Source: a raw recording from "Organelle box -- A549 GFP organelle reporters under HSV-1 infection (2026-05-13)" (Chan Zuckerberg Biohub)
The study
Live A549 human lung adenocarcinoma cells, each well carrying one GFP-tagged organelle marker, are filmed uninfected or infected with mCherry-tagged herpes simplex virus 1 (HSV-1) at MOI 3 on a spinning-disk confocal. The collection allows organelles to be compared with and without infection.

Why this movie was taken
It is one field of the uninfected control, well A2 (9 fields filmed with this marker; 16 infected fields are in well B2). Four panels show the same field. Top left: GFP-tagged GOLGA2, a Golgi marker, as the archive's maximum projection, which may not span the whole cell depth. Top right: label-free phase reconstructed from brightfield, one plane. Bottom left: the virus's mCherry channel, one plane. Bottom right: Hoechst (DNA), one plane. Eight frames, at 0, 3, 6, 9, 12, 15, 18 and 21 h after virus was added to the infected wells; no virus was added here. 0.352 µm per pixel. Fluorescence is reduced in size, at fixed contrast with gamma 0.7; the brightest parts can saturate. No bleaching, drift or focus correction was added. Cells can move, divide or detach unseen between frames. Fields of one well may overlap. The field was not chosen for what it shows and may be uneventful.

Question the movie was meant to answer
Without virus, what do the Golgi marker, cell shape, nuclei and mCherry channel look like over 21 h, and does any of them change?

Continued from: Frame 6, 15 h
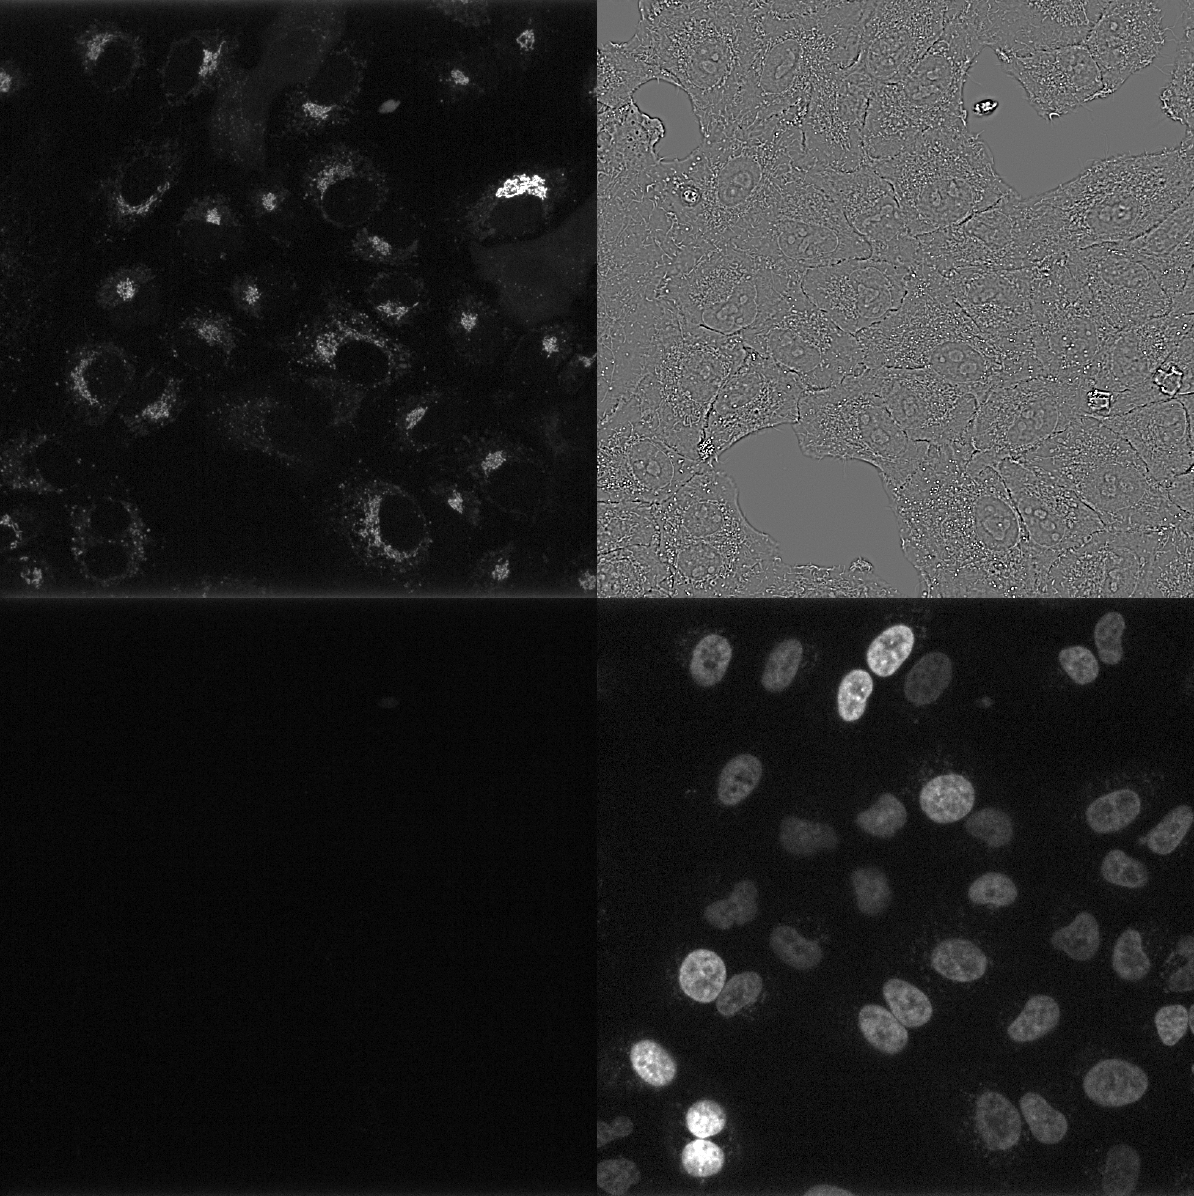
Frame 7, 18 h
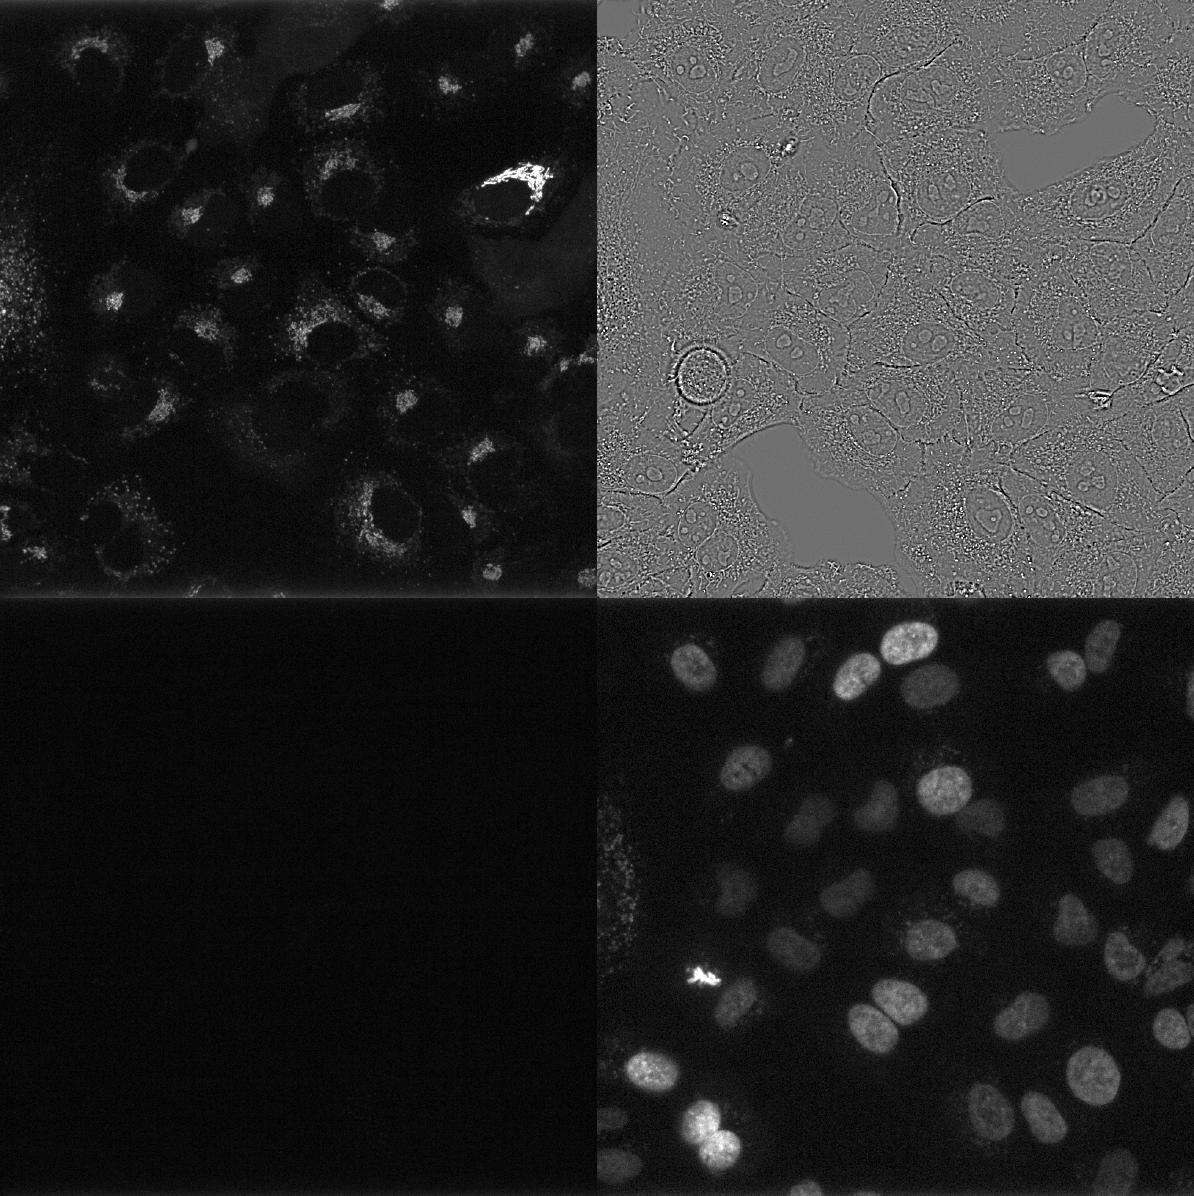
Another cell has entered mitosis, this time caught before its chromosomes separate. At the flank of the large island, a flat cell with a bright round nucleus and GOLGA2 curved around it has become a sphere, its chromatin condensed into one ragged, intensely stained plate. This is late prometaphase or early metaphase, with chromosome arms or unaligned chromosomes probably projecting from the plate. Only faint haze and a few puncta of GOLGA2 remain, so ribbon dispersal is well advanced before anaphase.

Interphase Golgi keeps remodelling: the brightest one has stretched from its cap into an arc along the nucleus. In the lower island, the paired nuclei have turned together and still share scattered GOLGA2, supporting a binucleate cell.

At the edge of the sheet, a broad field of puncta has come into view in both the GOLGA2 and Hoechst channels. Many of the same puncta glow in both, perhaps with a trace in mCherry, so they are probably mostly autofluorescent or dye-filled granules of one cell rather than Golgi. Advancing cells have narrowed both remaining gaps. The autofluorescent body has left the upper gap, and mCherry shows no virus-like signal in any cell.

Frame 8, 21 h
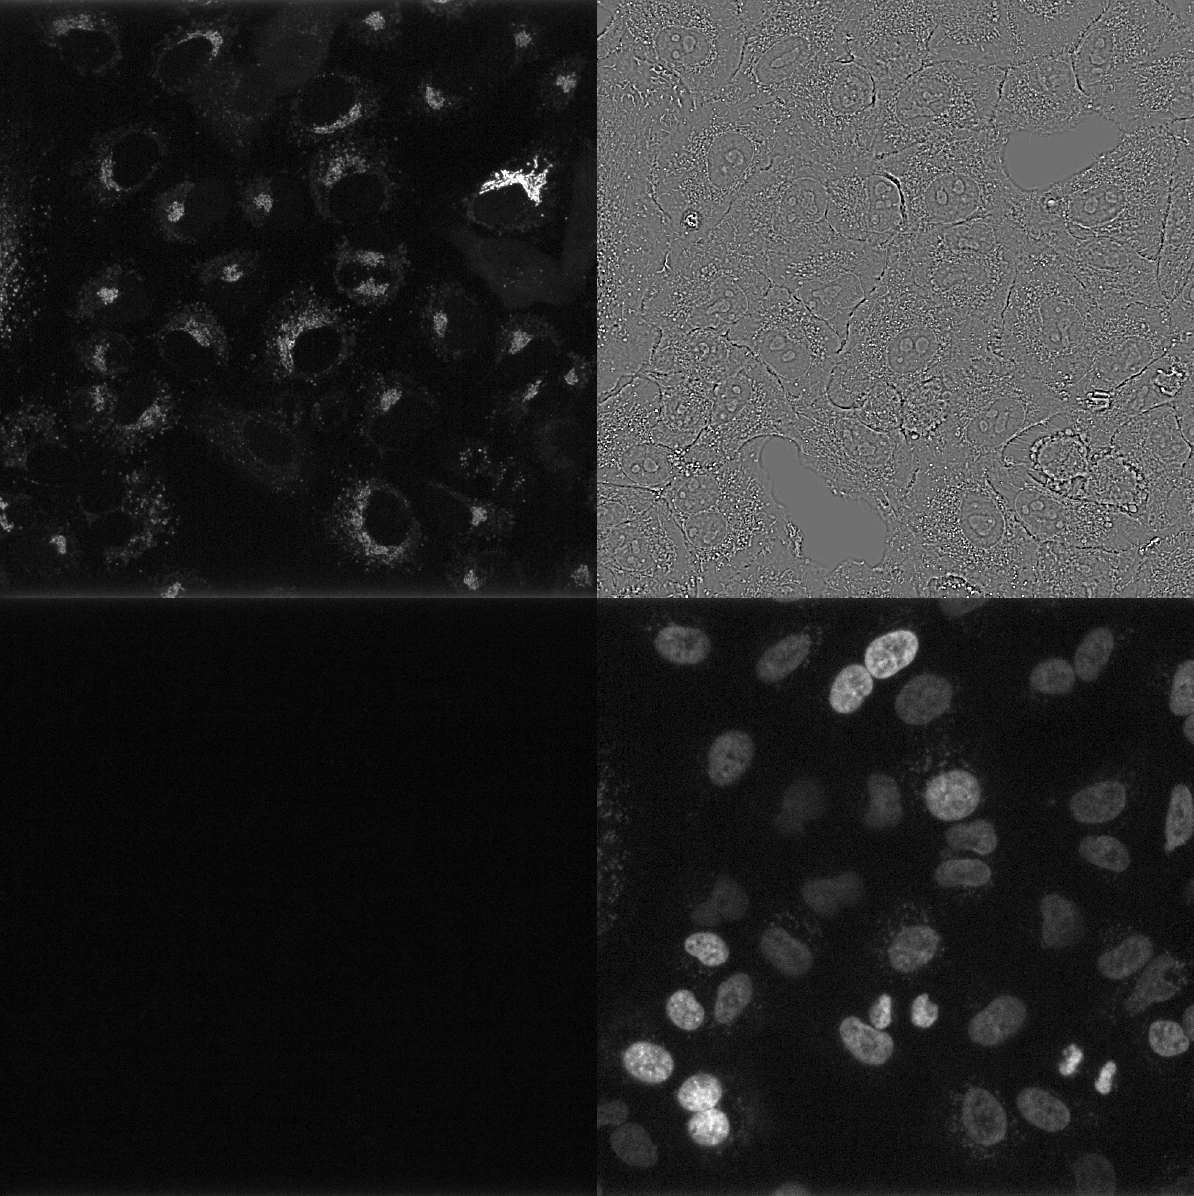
Three cells have divided or are finishing division, each at a different stage of Golgi rebuilding. The cell at the metaphase plate at 18 h has become two flattened daughters with small nuclei, each with a GOLGA2 cluster. Beside the lower gap, a cell with a large round nucleus and a compact Golgi has split. Its daughters are still rounded with scalloped, probably blebbing margins, their chromatin is compact, and GOLGA2 is only scattered puncta, so this is probably telophase or cytokinesis. Above the lower gap, one of two adjacent bright nuclei has been replaced by two small ones; GOLGA2 is barely visible there, as it was before division, so expression is probably low.

The paired nuclei in the lower island still touch and share scattered GOLGA2, again fitting a binucleate cell. The two large cells that once had perinuclear rings now hold about nine tenths of their marker on one side of the nucleus, against about seven tenths when the rings were fullest, so even these Golgi gathered without dividing. Both gaps have narrowed, leaving about 3% of the field open. Without virus, then, Golgi shape varies with the cell cycle and with slower interphase remodelling, while attached cells show no virus-like mCherry through 21 h.

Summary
These A549 cells kept cycling, spreading and reshaping their Golgi for 21 h. Interphase GOLGA2 was usually gathered beside the nucleus, but some clusters stretched, shifted or spread between frames. Two large cells with perinuclear rings slowly drew their marker to one side: the brighter half held about 70% when the rings were fullest and about 90% at 21 h. Mitosis caused deeper changes. At 12 h a flat prophase cell had its GOLGA2 loosened into a punctate ring. In the anaphase cell at 6 h and the metaphase cell at 18 h, only haze and puncta remained. Within 3 h of each of these stages, two daughters had compact clusters again. Other work shows that CDK1 phosphorylation of GM130 releases p115 and that ribbon unlinking in G2 is needed for mitotic entry (PMC9263219); the movie shows only the resulting changes. The small pairs at 0 h settled into interphase by 3 h, and more cells were dividing at 21 h. Division and cells moving into view raised the nuclear count from 31 to about 46, while open substrate fell from about 39% to 3% of the field.

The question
The movie answers this clearly for one uninfected field at 3 h resolution. Golgi shape changes without virus, through mitosis (6, 12, 18 and 21 h) and interphase remodelling (the brightest Golgi, the large rings). Scattered or ring-shaped GOLGA2 alone therefore does not indicate infection. Cells spread into a nearly continuous sheet, round up to divide and flatten again. Nuclei remain mostly smooth ovals apart from mitotic and young daughter nuclei, with no obvious wave of death. Hoechst in nuclei does change, falling to roughly half by 21 h, even in followed nuclei that did not divide and similarly in a second uninfected field; bleaching or dye loss is likely. Attached cells show no virus-like mCherry in any frame, even where GFP saturates, so visible bleed-through is negligible. The only signals are one faint detached body at 15 h, probably autofluorescent, and traces in cytoplasmic granules. Infection's effect cannot be judged here.

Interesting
1. *Probable cytokinesis failure.* The lower-island cell in anaphase at 3 h, its outline already narrowing at the waist, still had two touching nuclei at 21 h, sharing scattered GOLGA2. Extra centrosomes might keep its Golgi dispersed, but its marker was already a faint ring before mitosis, and a few puncta may be autofluorescent. Moderate confidence; a membrane label, centrosome label and faster imaging would test it. By contrast, one of two adjacent nuclei above the lower gap divided alone by 21 h, suggesting separate cells.

2. *Diffuse GFP without a clear Golgi.* A few broad, flat cells, at the upper and right edges of the islands, show this from 0 to 21 h, so it is a stable property of those cells; similar cells appear in the infected well at 0 h. They may make a truncated or mistargeted tag, or lose Golgi binding. Low confidence in the cause; staining endogenous GM130 and a second Golgi protein would separate these.

3. *Late cytoplasmic Hoechst puncta.* Several cells, including the large ones and the one with the bright round nucleus, have granules around their nuclei by 15–21 h, scarcely visible there at 0 h. Across the field the rise only modestly exceeds the growth in cell number. In these cells the granules tend to carry a trace of mCherry-channel signal and, around the bright round nucleus, do not match GOLGA2. Autofluorescent or dye-trapping lysosomes or lamellar bodies therefore seem likelier than mitochondrial DNA or contamination. Moderate confidence in the increase in these cells, low in its identity; LysoTracker, dye-free controls and a mycoplasma test would help.

